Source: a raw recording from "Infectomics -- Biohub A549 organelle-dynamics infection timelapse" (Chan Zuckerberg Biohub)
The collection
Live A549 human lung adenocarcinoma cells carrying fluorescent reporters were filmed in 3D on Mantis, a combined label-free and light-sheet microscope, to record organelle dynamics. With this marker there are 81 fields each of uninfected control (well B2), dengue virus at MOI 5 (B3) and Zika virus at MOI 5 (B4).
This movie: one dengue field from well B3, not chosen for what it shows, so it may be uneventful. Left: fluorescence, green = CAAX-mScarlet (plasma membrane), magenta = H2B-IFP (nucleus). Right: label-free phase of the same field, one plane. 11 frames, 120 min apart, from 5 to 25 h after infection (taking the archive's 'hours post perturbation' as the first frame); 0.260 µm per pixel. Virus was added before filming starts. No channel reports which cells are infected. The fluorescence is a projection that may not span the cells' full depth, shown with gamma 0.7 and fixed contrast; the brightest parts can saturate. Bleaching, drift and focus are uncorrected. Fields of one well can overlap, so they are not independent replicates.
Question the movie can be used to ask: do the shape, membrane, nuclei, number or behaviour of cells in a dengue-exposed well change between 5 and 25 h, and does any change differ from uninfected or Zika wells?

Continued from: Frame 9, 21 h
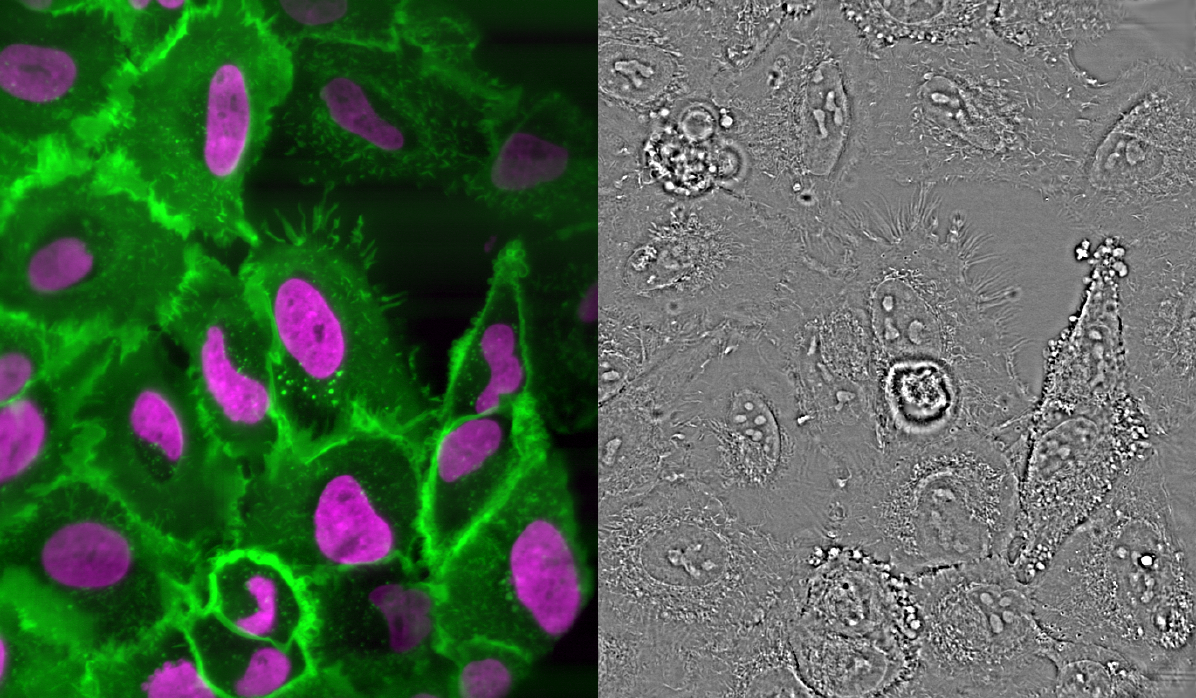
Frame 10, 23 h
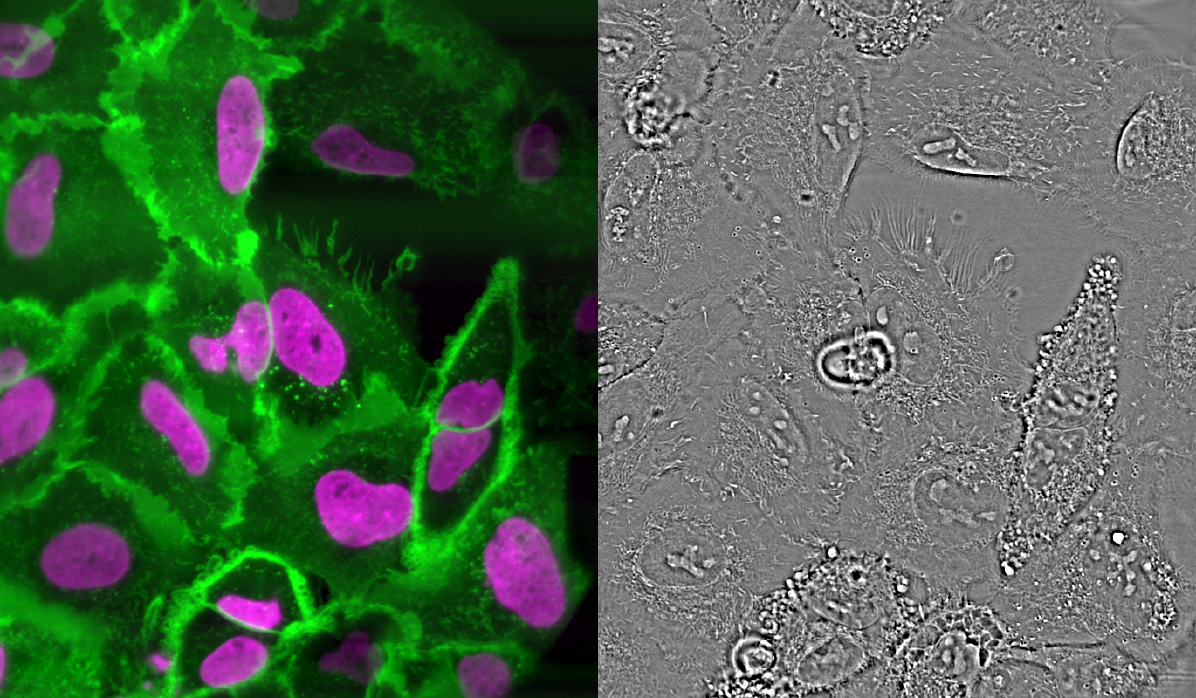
The sheet is still losing and shifting cells while most living ones stay attached. The central corpse has moved about 17 µm onto the neighbouring cell, whose curved nucleus is now deeply notched into two lobes joined by a bridge and pressed against a CAAX border. Pressure from the corpse, possibly during engulfment, or squeezing between cells could bend it; the smooth chromatin argues against apoptosis.

The right-hand pair stays contracted, with refractile blebs still crowding its tip and beads along its margins. Both nuclei are intact and drawn together across a shared membrane, and the upper one has lost its three lobes, so the distress suspected at 21 h has not become death.

At the bottom edge, the large budded nucleus is gone, and condensed H2B fragments lie beside a refractile sphere there, so a third death is probable. A nearby cell has drawn in, and its nucleus is now ringed by large, polygonal, phase-dark vacuoles that CAAX does not outline. They are therefore probably swollen internal compartments rather than surface folds. In other work, Zika makes ER-derived vacuoles [PMC6971992]; whether these come from ER or dengue is unmarked here.

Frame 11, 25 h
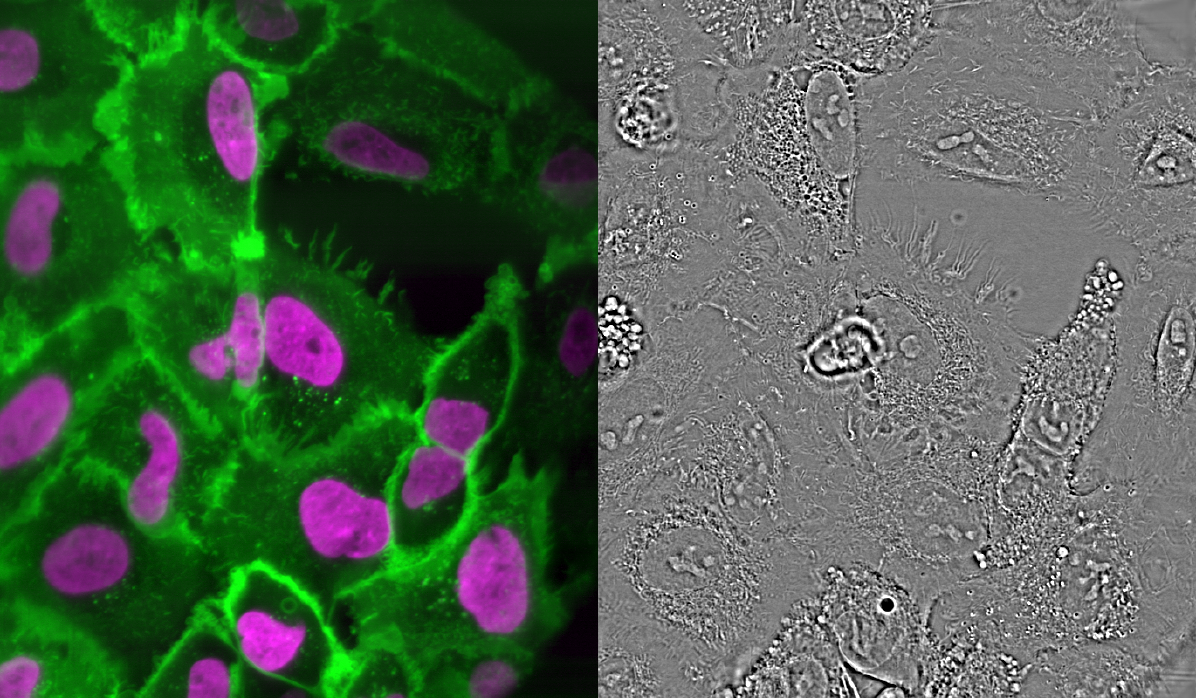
The sheet stays mostly attached, but one upper cell has newly filled with closely packed, phase-dark vacuoles, mostly about 1–3 µm wide, around its nucleus. Its nucleus is smooth and its CAAX footprint still spread, while its free edge has straightened, suggesting tension. The vacuoles are darker than cytoplasm, opposite to the dense nucleoli, and CAAX does not outline them, so swollen internal compartments are likelier than lipid droplets or surface folds. Similar cells appear at 25 h in another dengue field and, with larger vacuoles, in a Zika field, but not in three uninfected fields. Swollen ER is probable but unlabelled.

At the left edge, a refractile cluster of CAAX-lined blebs has replaced a cell with a small nucleus, while the older upper-left corpse is still visible, so this is probably a fourth death. The central corpse remains over the notched nucleus, now squeezed into a narrow bar and side lobe, which supports compression without establishing engulfment.

The right-hand pair is separating into two outlines with more compact nuclei, and blebs still cover the upper cell's tip. At the bottom, a CAAX-ringed, phase-dark sphere about 4 µm wide within a living cell is probably a macropinosome or vacuole.

By 25 h, four probable deaths, two at the field edge, stand among mostly intact cells.

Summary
A549 cells hold together as a loose epithelial sheet, crawling by ruffled protrusion, rearranging their contacts and replacing or losing cells. From 5 to 15 h, cells moved into open substrate and narrowed the gaps. A left-hand cell probably divided between 7 and 9 h, since two flat cells with interphase-like nuclei stood there by 11 h, and a second division is likely at 19–21 h. Several nuclei bent and then smoothed, which fits reversible mechanical deformation. At 15 h the right-hand group formed a smooth, concave edge, suggesting actomyosin tension.

At 17 h the central cell contracted onto retraction fibres, and by 19 h it and an upper-left cell had become bleb clusters, two probable apoptoses. Neighbours moved into the central space by 21 h, while the right-hand gap reopened. A corpse then lay over a deeply notched nucleus at 23–25 h. Two more probable deaths followed at the field edge, at 23 and 25 h. A bottom cell at 23 h and an upper cell at 25 h filled with phase-dark perinuclear vacuoles. Most cells stayed attached with intact nuclei, and a rough count gives about 20 nuclei at both ends of the movie.

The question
Yes within this field, and provisionally against controls. Shape and contacts changed throughout, mostly as ordinary, reversible motility that uninfected cells also show. From 17 h the field changed further: four probable deaths (two at 17–19 h, one at 23 h, one at 25 h) and two vacuolated cells. Another dengue field and a Zika field also gained bleb-cluster corpses from 17 h and vacuolated cells by 25 h. Three uninfected fields showed neither. Nuclei rose in those uninfected fields (by eye roughly 15 to 18, 14 to 27 and 18 to 30) but not here, and their bare substrate fell to 2–8% of the field against about 11% here. Lobed and budded nuclei occur in uninfected cells too, so they are not a sign of infection. In another A549 study at MOI up to 5, virus output peaked as early as 24 h while infection-induced death became prominent only at 48 h [PMC3817122], so these would be early deaths. The contrast supports flavivirus cytotoxicity, but infection is unmarked, each condition is one well, few fields were compared and cells cross field edges. Dengue and Zika cannot be separated here. All fields should be scored blind.

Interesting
1. Two of the four dying cells had abnormal nuclei beforehand: the central cell carried a bleb from 5 h that stood apart at 17 h, and the bottom cell's nucleus was budded from 15 h. The upper-left nucleus was lobed at 15 h. Envelope weakness or missegregated DNA might predispose cells to die. Low confidence, since blebbed nuclei also occur in uninfected fields without visible death. Test bleb status against survival across all wells, with lamin and cGAS markers.

2. Nuclei repeatedly notched and recovered: one was a dumbbell at 15 h, smoother at 17 h, folded again at 19 h and smooth at 21 h. Its notch held a granular, CAAX-spotted organelle cluster, so pressure from the Golgi and centrosome region joins cytoskeletal pulling and crowding as a cause. Moderate confidence in reversibility, low in mechanism. Test with faster imaging, actin, centrosome and lamin A/C labels, and myosin inhibition.

3. Phase-dark vacuoles filled one upper cell within two hours, by 25 h, while it remained spread. Their low density and lack of CAAX argue against lipid droplets and plasma-membrane folds. Zika is known to make ER-derived vacuoles before paraptosis-like death [PMC6971992], and the Zika field shows larger ones. High confidence in the texture and moderate in a link to infection, low in its origin. Label ER and lysosomes, fix for dengue NS3 or dsRNA, and compare its frequency and the fate of vacuolated cells between wells.

